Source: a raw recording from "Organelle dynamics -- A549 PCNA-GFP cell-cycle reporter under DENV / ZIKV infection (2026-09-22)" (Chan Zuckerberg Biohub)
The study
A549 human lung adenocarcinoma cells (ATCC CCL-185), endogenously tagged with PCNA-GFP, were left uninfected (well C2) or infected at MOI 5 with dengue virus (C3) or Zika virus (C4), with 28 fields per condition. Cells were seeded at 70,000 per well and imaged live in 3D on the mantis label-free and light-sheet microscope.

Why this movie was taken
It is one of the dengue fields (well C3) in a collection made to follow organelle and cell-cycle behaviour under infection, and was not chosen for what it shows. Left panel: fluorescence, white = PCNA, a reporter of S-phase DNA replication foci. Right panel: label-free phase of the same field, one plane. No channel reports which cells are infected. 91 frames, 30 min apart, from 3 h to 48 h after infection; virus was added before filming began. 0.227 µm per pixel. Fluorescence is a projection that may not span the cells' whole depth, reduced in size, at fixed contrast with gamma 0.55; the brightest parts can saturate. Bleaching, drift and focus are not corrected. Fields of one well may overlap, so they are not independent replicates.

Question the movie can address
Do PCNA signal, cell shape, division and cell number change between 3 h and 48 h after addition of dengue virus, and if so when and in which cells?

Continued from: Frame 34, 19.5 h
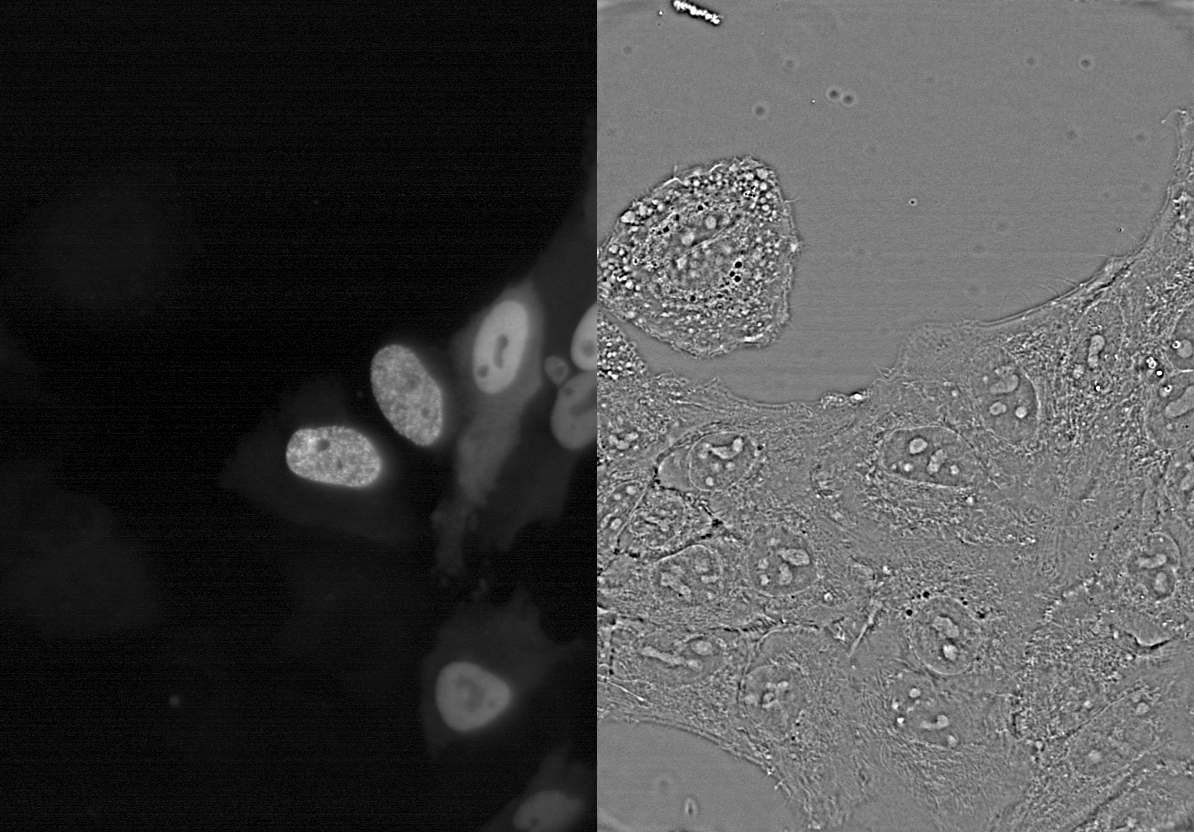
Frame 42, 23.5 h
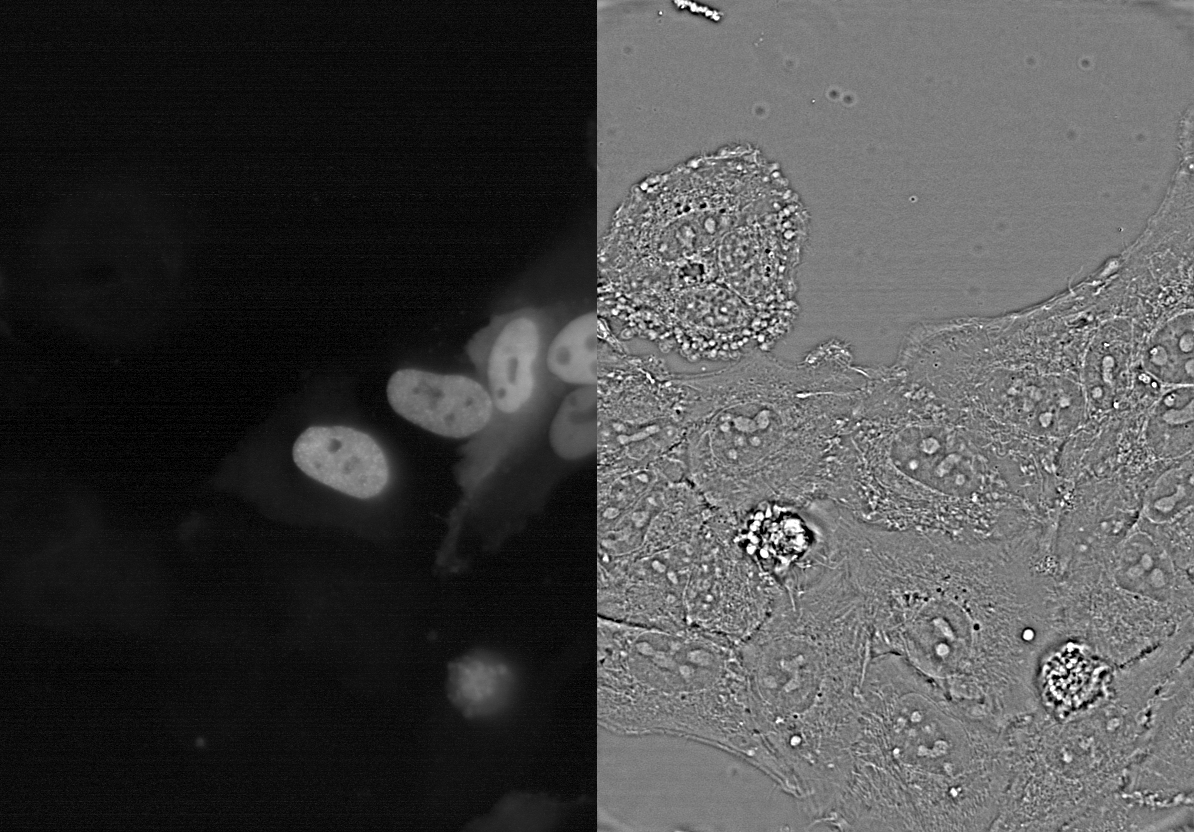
The first clear deaths occur here, while division continues beside them. Two cells collapse between 21.5 and 22 h. The followed daughter from the 8 h division, still focus-free after about 13.5 h and so probably in G1, shrinks abruptly. PCNA stays concentrated in its condensed nucleus while blebs surround it, which argues against mitotic envelope breakdown; by 23 h, PCNA fills a ragged body that never respreads. The other, a daughter of the 7.5 h division in the left-hand group, bursts into blebs and compacts, so both die about 14 h after mitosis. This sequence suggests apoptosis, with caspases driving actomyosin contraction and nuclear collapse. In A549 cells dengue activates ER-stress signalling by 24 h (PMC2045667), but infection is unconfirmed here.

In the left-hand group, the cell that carried faint puncta at 17 h loses its nucleoli at 20 h, rounds at 20.5 h and is two cells by 21 h, which supports late replication followed by G2. In the isolated island one of the two cells rounds on retraction fibres at 22.5 h; two blebbing daughters border a gap at 23 h, and three nuclei fill the respread island by 23.5 h.

The paired nuclei lose their foci between 19.5 and 20.5 h, ending an S phase of 7–8 h. Smooth PCNA since then fits G2, although coarse late foci were never seen.

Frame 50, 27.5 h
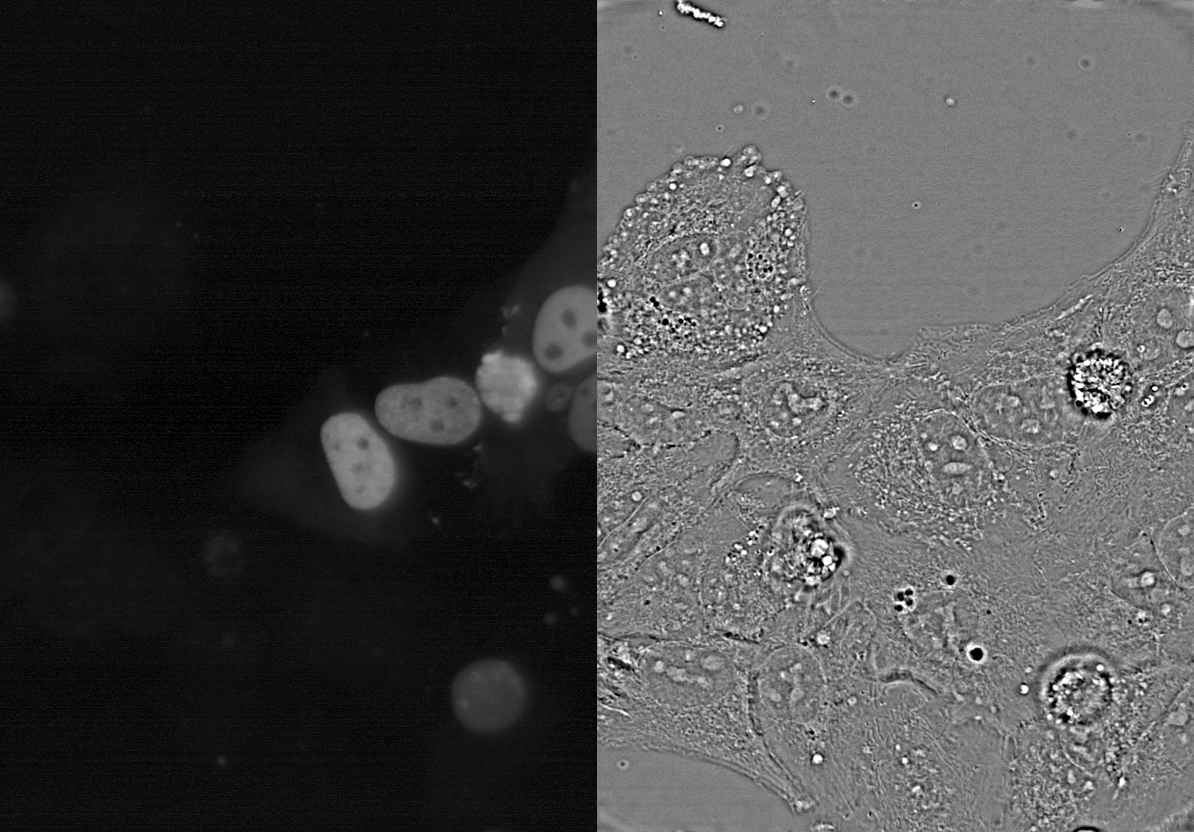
Deaths accumulate between 24 and 27.5 h while mitosis continues. A cell beside the island, at the field's left edge, becomes a blebbing compact body by 24.5 h, a third probable death. The PCNA-rich elongated cell is the fourth: between 26.5 and 27 h it pulls in its long process, leaving fragments behind, and by 27.5 h is a compact, lobed body. As in the earlier deaths, apoptosis fits this fast contraction best; the cell showed no S-phase foci beforehand. Dengue toxicity, death signals from neighbours, or imaging stress could each contribute.

The followed daughter's corpse changes from ragged at 24 h to a smooth, dimmer sphere by 26 h, probably secondary necrosis: its failing membrane balloons and PCNA leaks out. Beneath it, a barely labelled flat cell rounds on retraction fibres at 25 h, is blebbing and respreading by 26 h, and two nuclei abut along a straight boundary there by 27–27.5 h, so it probably divided.

The paired nuclei stay smooth about 7 h after their foci vanished, strengthening G2. They have not entered mitosis, unlike the first cell after two hours; one pair cannot establish viral delay. The three-cell island survives, still vesicle-rich, and joins the group.

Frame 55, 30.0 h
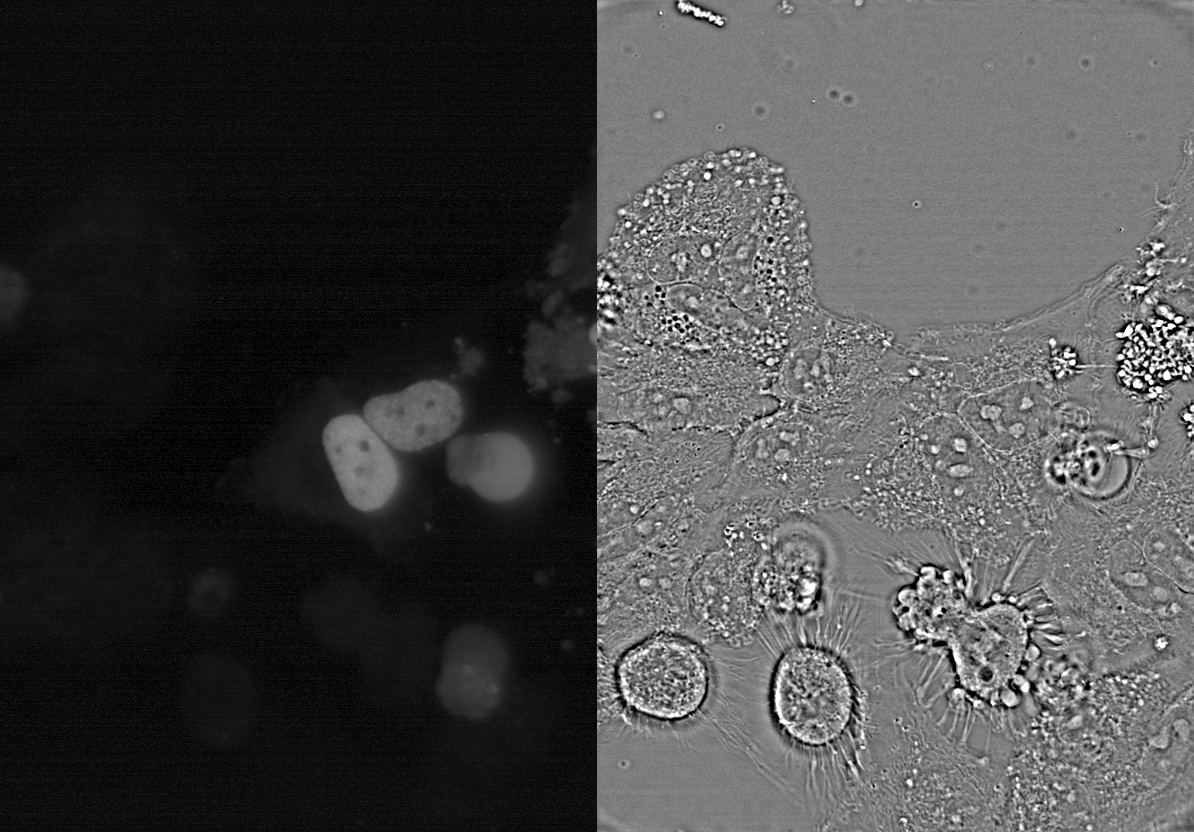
Death and division now run side by side. The edge cell carrying the micronucleus-like body is a fifth probable apoptosis: its nucleus is intact at 29 h, but by 29.5 h the cell has burst into PCNA-containing blebs around a smaller, brighter nucleus, and by 30 h it is fragmenting. The elongated cell's corpse follows the earlier secondary-necrosis course, changing from lobed to smooth by 28.5 h, then ballooning as its membrane fails.

Beside the vesicle-rich island, a barely labelled cell contracts at 28 h, becomes two daughters at 28.5 h and respreads by 29 h, so cycling persists past 28 h.

Between 29.5 and 30 h, three neighbouring flat cells retract together. Two become smooth and round on retraction fibres, after the nucleoli of at least one faded at 29.5 h, so mitosis is the likeliest reading. One of them descends from the 6 h division, which would make a complete cycle of about 24 h in the presence of virus. The third is a two-lobed, blebbing body, either a separating pair of daughters or a dying cell.

The paired nuclei draw together without mitosis, lengthening the presumed G2 to about 9.5 h. Dengue remains a possible but untested cause.

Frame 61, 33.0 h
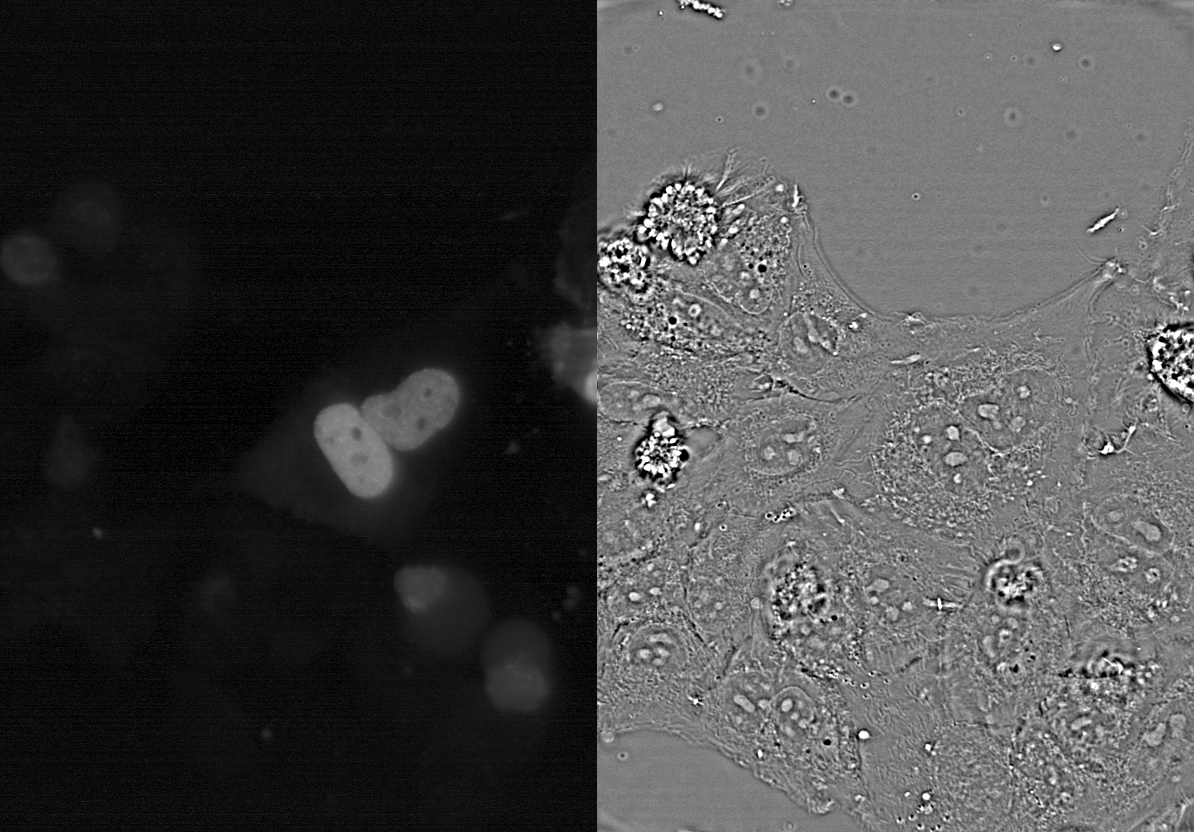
The synchronous rounding at 30 h resolves as division. The smooth round cell nearest the left-hand group is flat by 30.5 h, and two nuclei lie in its place by 31 h. Its neighbour, from the 6 h division, is elongated and pinched at 30.5 h with blebs at both ends, as in cytokinesis, and becomes two daughters by 31 h. That lineage has therefore gone from one mitosis to the next in about 24 h. The two-lobed blebbing body also flattens into two nucleated areas, favouring mitotic exit, although separation is not resolved.

Death continues elsewhere. A barely labelled cell in the left-hand group contracts into blebs around 30.5 h and stays compact for 2.5 h, a sixth probable apoptosis. At 32.5–33 h a vesicle-rich cell on that group's free edge pulls back onto retraction fibres and becomes a blebbing ball, probably dying too. The elongated cell's corpse drifts free as its ballooned part dims, consistent with soluble PCNA leaking out around a condensed nuclear remnant.

The paired nuclei remain smooth and pressed together; richer cytoplasmic PCNA still surrounds only the brighter one, as in two adjoining cells. Their presumed G2 reaches about 12.5 h. Infection status remains unknown.

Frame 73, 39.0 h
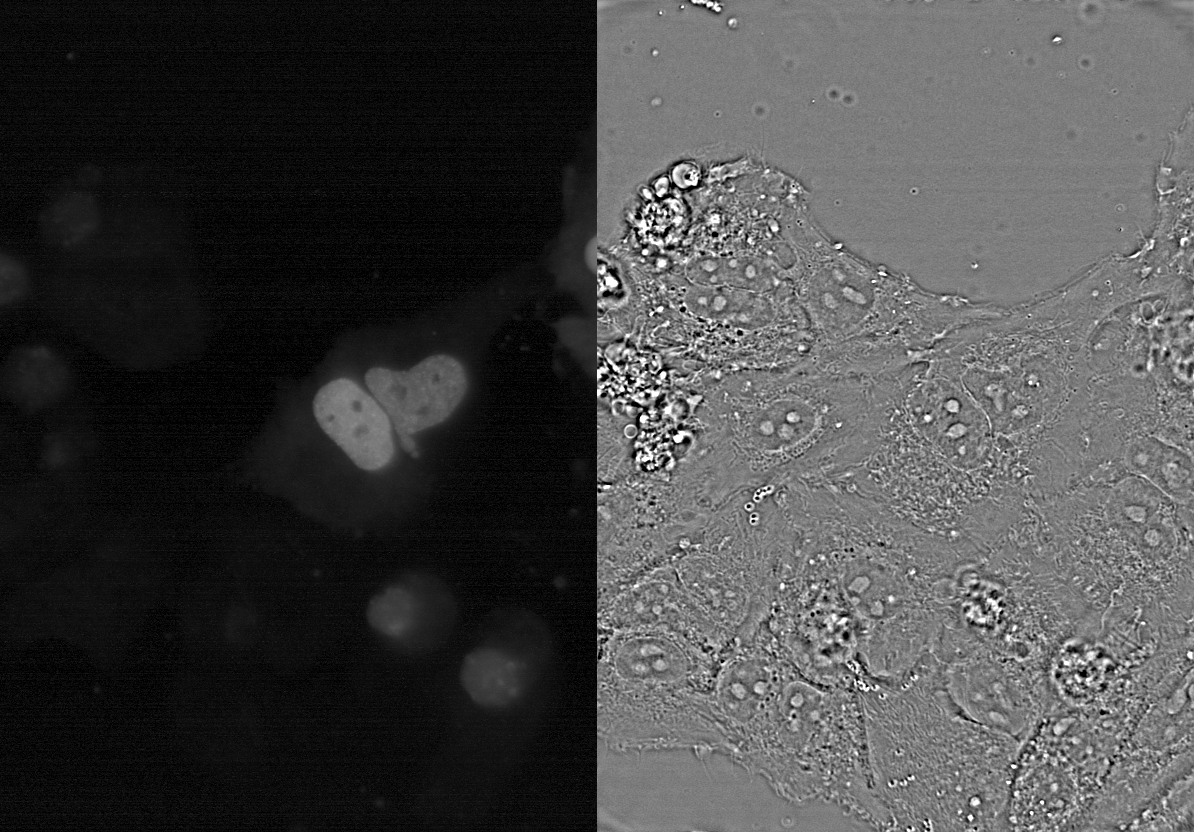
Cell loss continues while the paired nuclei stay outside S phase and do not reach mitosis. The vesicle-rich free-edge cell never respreads and becomes a lumpy, ballooning body, confirming its probable death as the seventh. Between 35 and 36 h another cell in the left-hand group bursts into blebs beside the sixth corpse, an eighth probable apoptosis. The clustering could reflect local viral spread, death signals or shared stress. The older corpses keep condensed PCNA remnants inside dim balloons.

The cytoplasm around the brighter paired nucleus holds clearly more PCNA than the cytoplasm extending from its partner, so two adjoining cells fit better than one binucleate cell. Their presumed G2 now reaches about 18.5 h, suggesting arrest or cycle exit. By 39 h the dimmer nucleus has a narrow tail along its partner, probably from squeezing or a weakened lamina.

At the edge, the collapsed cell's condensed, bright nuclear PCNA fades abruptly between 34 and 34.5 h, consistent with a failing nucleus, which supports its death. The PCNA-bearing sheets that spread there from about 34.5 h more likely belong to a neighbour, whose bright compact nucleus comes into view from 38.5 h. No division is clearly resolved.

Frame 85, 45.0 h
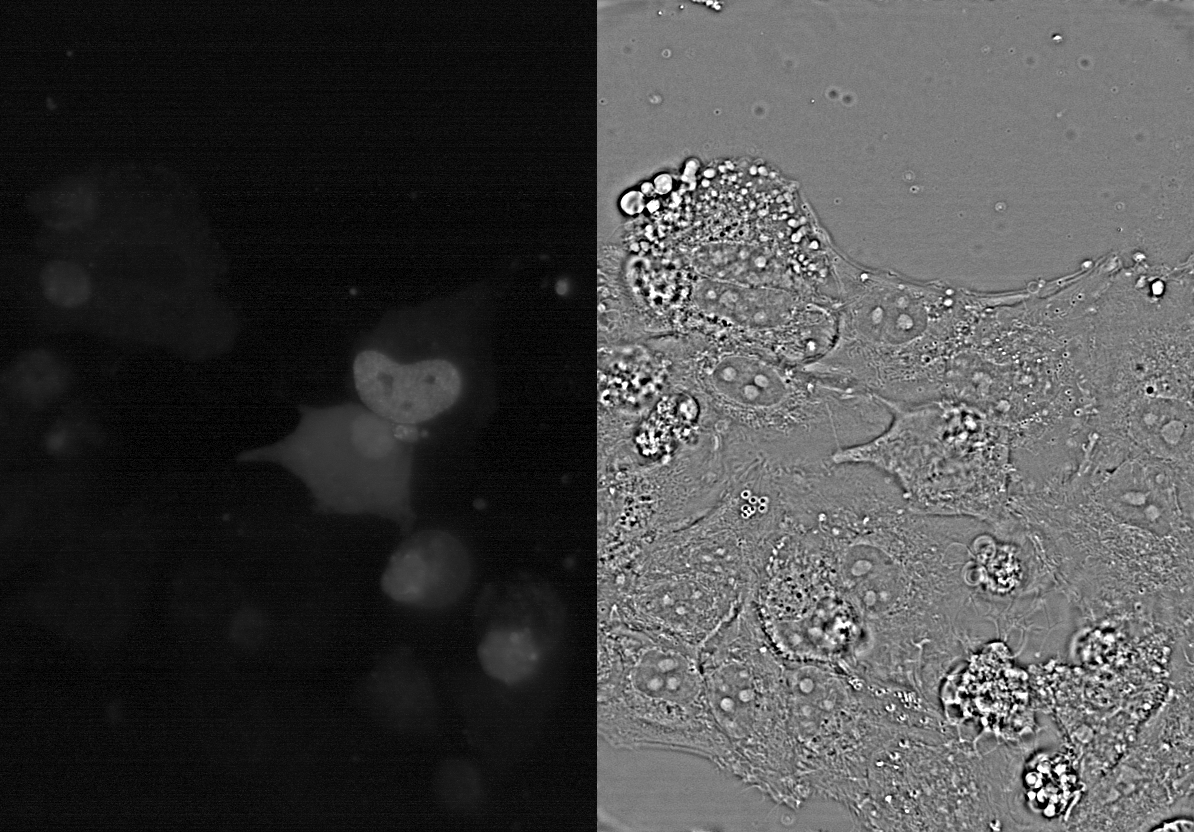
One of the two paired cells is now dying. Between 41.5 and 42 h its cell body contracts and coarsens and its nucleus narrows and brightens; the nucleus loses its nucleolar gaps by 43 h and is a smooth sphere by 43.5–44 h as the body retracts into points. By 45 h PCNA has flooded that cytoplasm, so the nuclear envelope has failed while the plasma membrane still largely retains protein. Prior nuclear collapse and failure to round argue against mitosis. This slower death, without prominent blebbing, may differ from the earlier apoptosis-like ones.

The released PCNA stops at a sharp border outside the partner nucleus, which sits in its own dim cytoplasm; this confirms two cells, probably sisters. The survivor is kidney-shaped and focus-free, with presumed G2 near 24.5 h. Its tail has become small PCNA-bearing bodies.

Death accelerates: a PCNA-labelled edge cell, its nucleus intact at 41 h, bursts into PCNA-filled blebs by 41.5 h, and at least two barely labelled cells collapse at the lower margin between 41.5 and 43 h. Nearby, another cell contracts at 43.5 h and is flat again by 44 h without resolved daughters. The left-hand group's free-edge cytoplasm fills with vesicles, suggesting stress. Late dengue toxicity fits, but infection remains untested.

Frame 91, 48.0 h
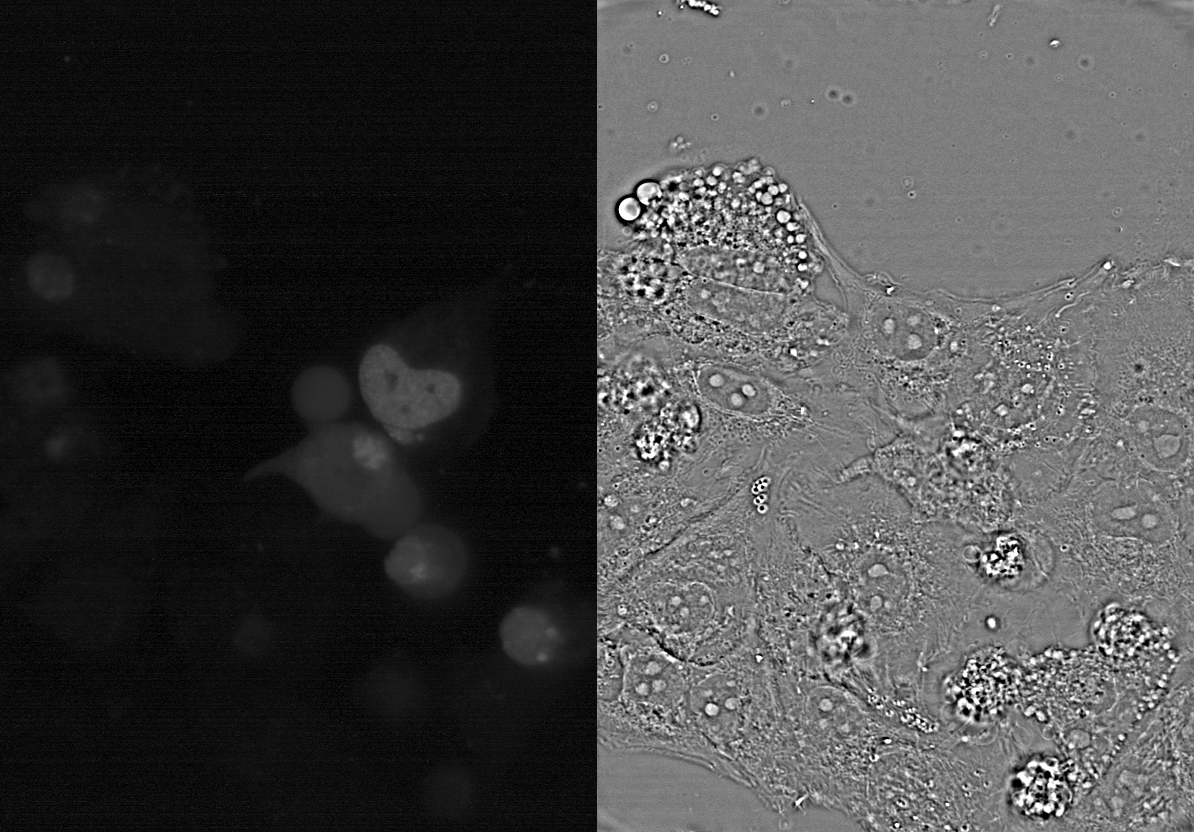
The dying partner cell is ballooning as its membrane loses cortical support. One corner bulges at 45.5 h and is a smooth PCNA-filled sphere by 46 h, while the opposite end swells into a rounded lobe. PCNA fills the sphere evenly and the coarsest granules stay in the cell body, so cytosol is probably herniating where membrane has detached from actin. PCNA in this cell changes little between 45 and 47.5 h, so the membrane is not yet widely open. The nuclear remnant becomes lobed and clumped, probably collapsed chromatin. This favours a swelling, lytic-type death, though late apoptosis could also balloon.

The survivor stays focus-free and more sharply bent, its presumed G2 now about 27.5 h. One older corpse loses its dim balloon by 47.5 h, consistent with membrane rupture. No division is visible.

Overall, cells here divided and entered S phase early, then began dying from about 22 h while others went on dividing until about 30 h, and many flat cells remain. The timing fits dengue toxicity, but attribution needs the uninfected well and an infection marker.

